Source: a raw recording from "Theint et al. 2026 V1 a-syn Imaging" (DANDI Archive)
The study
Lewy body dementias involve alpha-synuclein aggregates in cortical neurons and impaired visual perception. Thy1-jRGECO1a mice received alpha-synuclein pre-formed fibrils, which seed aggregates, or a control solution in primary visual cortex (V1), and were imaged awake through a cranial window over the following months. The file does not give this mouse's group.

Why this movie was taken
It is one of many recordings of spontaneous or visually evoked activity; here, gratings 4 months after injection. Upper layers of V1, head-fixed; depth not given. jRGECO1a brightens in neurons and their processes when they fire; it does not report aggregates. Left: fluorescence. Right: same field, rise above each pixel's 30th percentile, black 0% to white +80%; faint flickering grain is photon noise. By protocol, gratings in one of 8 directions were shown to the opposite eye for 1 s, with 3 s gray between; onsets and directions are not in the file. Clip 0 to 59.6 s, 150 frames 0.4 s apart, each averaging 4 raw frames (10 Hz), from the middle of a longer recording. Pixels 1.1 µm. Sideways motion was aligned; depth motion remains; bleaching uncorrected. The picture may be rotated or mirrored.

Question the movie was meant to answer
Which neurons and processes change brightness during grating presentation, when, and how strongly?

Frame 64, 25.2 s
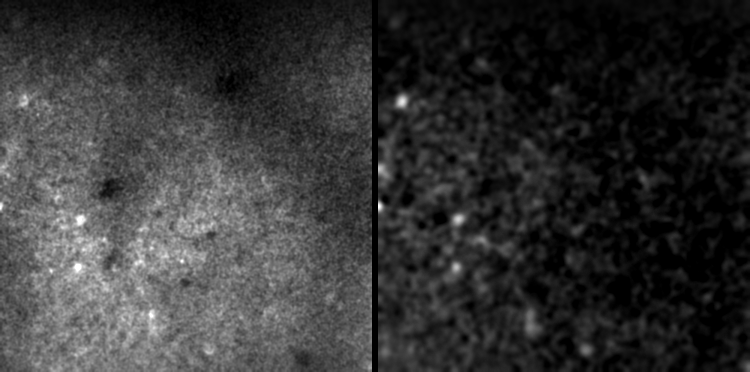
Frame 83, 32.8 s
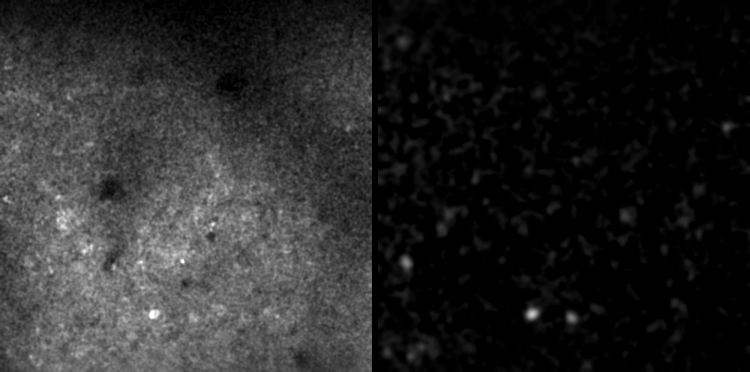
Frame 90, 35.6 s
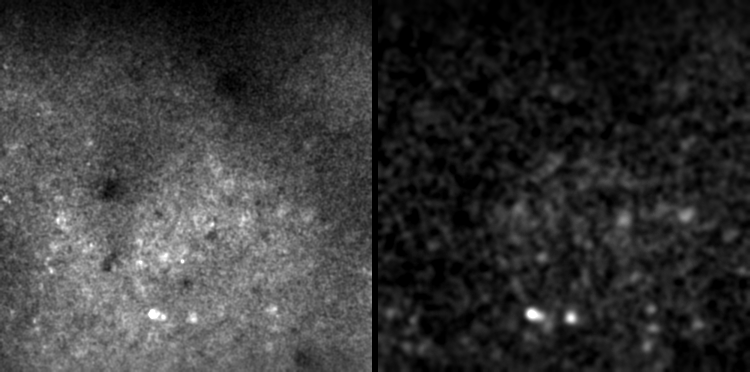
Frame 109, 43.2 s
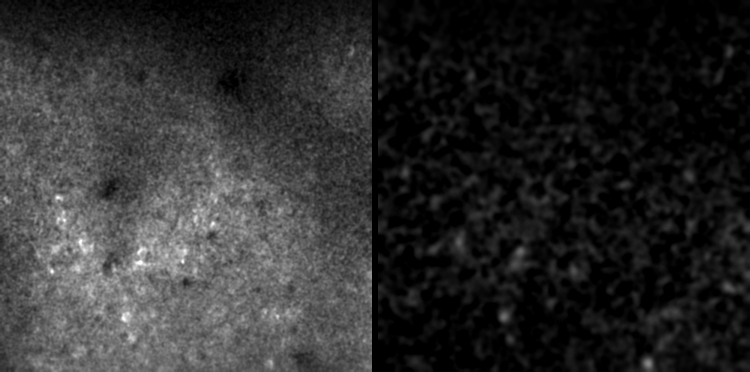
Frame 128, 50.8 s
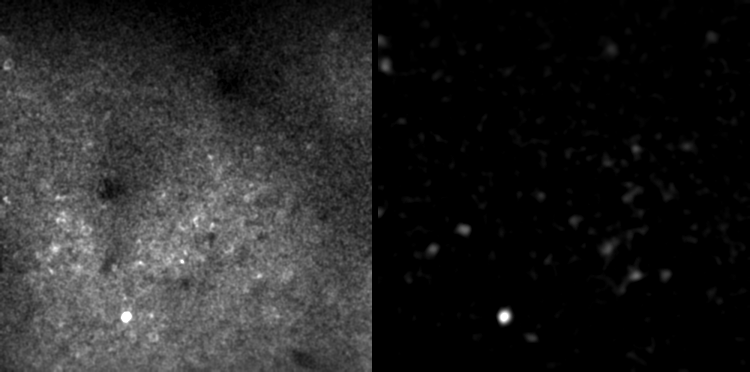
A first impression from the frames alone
The set of dominant neurons changes around the 24-27 s displacement and does not change back in the clip. Seen: the left-side neuron and the first-active neuron repeatedly reach or approach the ceiling up to about 23-27 s (for example 4.8, 11.6, 23.2-25.2 s), then show at most weak rises in the sampled frames. The lower two-lobed neuron is not obvious before about 25 s, yet bursts repeatedly from 30 s to the end. The switch brackets the clearest depth shift. The notes describe the shift as temporary because the puncta recover by 27.6 s. Inference: either the plane settled at a slightly different depth or tilt, or the active ensemble changed with behavioural state or with the gratings shown. A lasting small offset would affect every early-versus-late comparison.

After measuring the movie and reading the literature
Different neurons take over, some return later
In one minute of recording from mouse visual cortex, different cells become the most active after a brief image disturbance, but the image returns to nearly the same place and about half of the leading early cells become strongly active again, so this looks like ordinary changing activity and not a lasting focus change.

Three tests that would settle this cannot be run: there is no depth stack, no behaviour or stimulus timing, and no recording outside the 60 s excerpt. One that was run came out against a special moment: the population change at 25.6 s is not unusual once every split is considered (p = 0.14), and in raw traces the largest change falls at 40 s.

What the first reader saw is nevertheless real for the named cells. The left neuron exceeds 40% dF/F in 12 frames before the disturbance and 5 after it; the first-active neuron in 12 and 1. The lower two-lobed neuron goes from 0 to 17 and the right-of-centre neuron from 2 to 11. Only 3 of the top 20 cells are shared between early and late.

'Does not change back' is wrong for a good part of the population. The early pattern is suppressed at 28-40 s, then returns in part at 40-52 s (correlation 0.27 and 0.24, p 0.002 or less), when 11 of the 20 leading early cells reach at least half their earlier maximum. Eight of the 20 leading late cells had already been strongly active before 24 s. The left cell also fires at its ceiling during the disturbance.

Of the two proposed causes, a lasting change of plane is the weaker. Only 1 of 124 quiet-cell images differs clearly between early and late, no more than in controls within each period. Nine of nine tiles agree, and the two-lobed cell's raised quiet contrast fades again. Evidence the other way is small but present: early-late agreement is slightly lower than within-period agreement, displaced-image signature is slightly raised just after the shift, and injected offsets of 10-20% lie within the scatter. There is also a weak spatial gradient. So a small offset remains possible; one large enough to cause the switch is unlikely.

Turnover is not peculiar to this movie: at the same split, 4 of 5 others show early/late bias above shifted traces, though 111 keeps a similar overall pattern. A switch coinciding with an image dip is clear in only one of the five (p = 0.10 together). Whether state, movement or grating order drives the change is untested.

The nearest paper I opened reports that about 40% of active V1 neurons remain active five minutes later (PMC8376248); axial-motion artefacts are also known (PMC7318612). What remains is a faster, single-movie example of known turnover. The source paper could not be opened.

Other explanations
1. Lasting depth or tilt offset large enough to cause the switch: about 5%. For: timing, slight gradient, slightly raised projection after the shift, high resting-contrast correlation. Against: 123 of 124 quiet-cell images not clearly changed, 9 of 9 tiles, fading two-lobed contrast, 11 of 20 early cells returning, left cell at ceiling during the shift. A small offset (under about 20% of the disturbance) is not excluded and could alter weak cells.
2. Movement or arousal caused both displacement and switch: about 15%, compatible with the best explanation. For: dip and low correlation coincide here and in 045 (dip 18.0 s, minimum 16.0 s, 6th percentile); over all six movies p = 0.031. Against: the main movie was selected for this; the other five alone give p = 0.10; 939 is at the 82nd percentile, 196 32nd, 207 26th, 111 12th; the main minimum itself is p = 0.14 and moves to 40 s in raw traces. Dip times were chosen post hoc.
3. Grating sequence: about 25%, compatible with the best explanation. Not testable. The population rhythm peaks at 0.32 Hz here, not 0.25 Hz as in 111; black-screen movies 207 and 045 turn over too.
4. Processing artefact: under 3%. Mean brightness has no step and raw traces show the named-cell changes.

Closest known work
Nearest, opened in passages: PMC8376248 (Pérez-Ortega 2021, eLife). In awake mouse V1 layer 2/3 only 42% (spontaneous) and 37% (evoked) of neurons stayed active in a session 5 minutes later. Same: which V1 cells are active changes over minutes, with and without stimuli. Differs: GCaMP, 5-minute sessions, no displacement. Left over here: only a faster example within one minute, with partial return, in one movie.
PMC7318612 (Ryan 2020, J Physiol; opened in passages): axial shifts of microns in awake V1 imaging mimic activity at boutons; somata change relatively little. Same artefact concern; differs in structure imaged and in having a reference volume.
PMC8397766 and PMC9731438 (drift in V1 over days to weeks; abstracts only): longer timescales.
PMC8643497 (alpha-synucleinopathy cortex; abstract only): related model, different question.

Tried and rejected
- Lateral shift: 1.2 s blocks within 0.3 px.
- First displaced-image projection was circular; a held-out version shared noise with its template frames; the version with template frames excluded and an injected positive control replaces both.
- The step at 25.6 s as a significant change point: p = 0.14 over all splits. Own-movie minima: 111 p < 0.0025, 196 p = 0.02, the others 0.16-0.53.
- Resting contrast as evidence of depth change: not specific.
- Grating onsets from population rhythm: failed here.
- Image dips as a general trigger: other five movies p = 0.10. The strict focus threshold missed the main dip, so dip times were set post hoc.
- Excerpt and processing: averaging 4 frames cannot create opposite changes in neighbouring cells. The 30th-percentile baseline and ceiling can exaggerate contrast; raw traces keep the named-cell result but not the timing of the population minimum. A 60 s excerpt makes any slow fluctuation look like early and late sets.

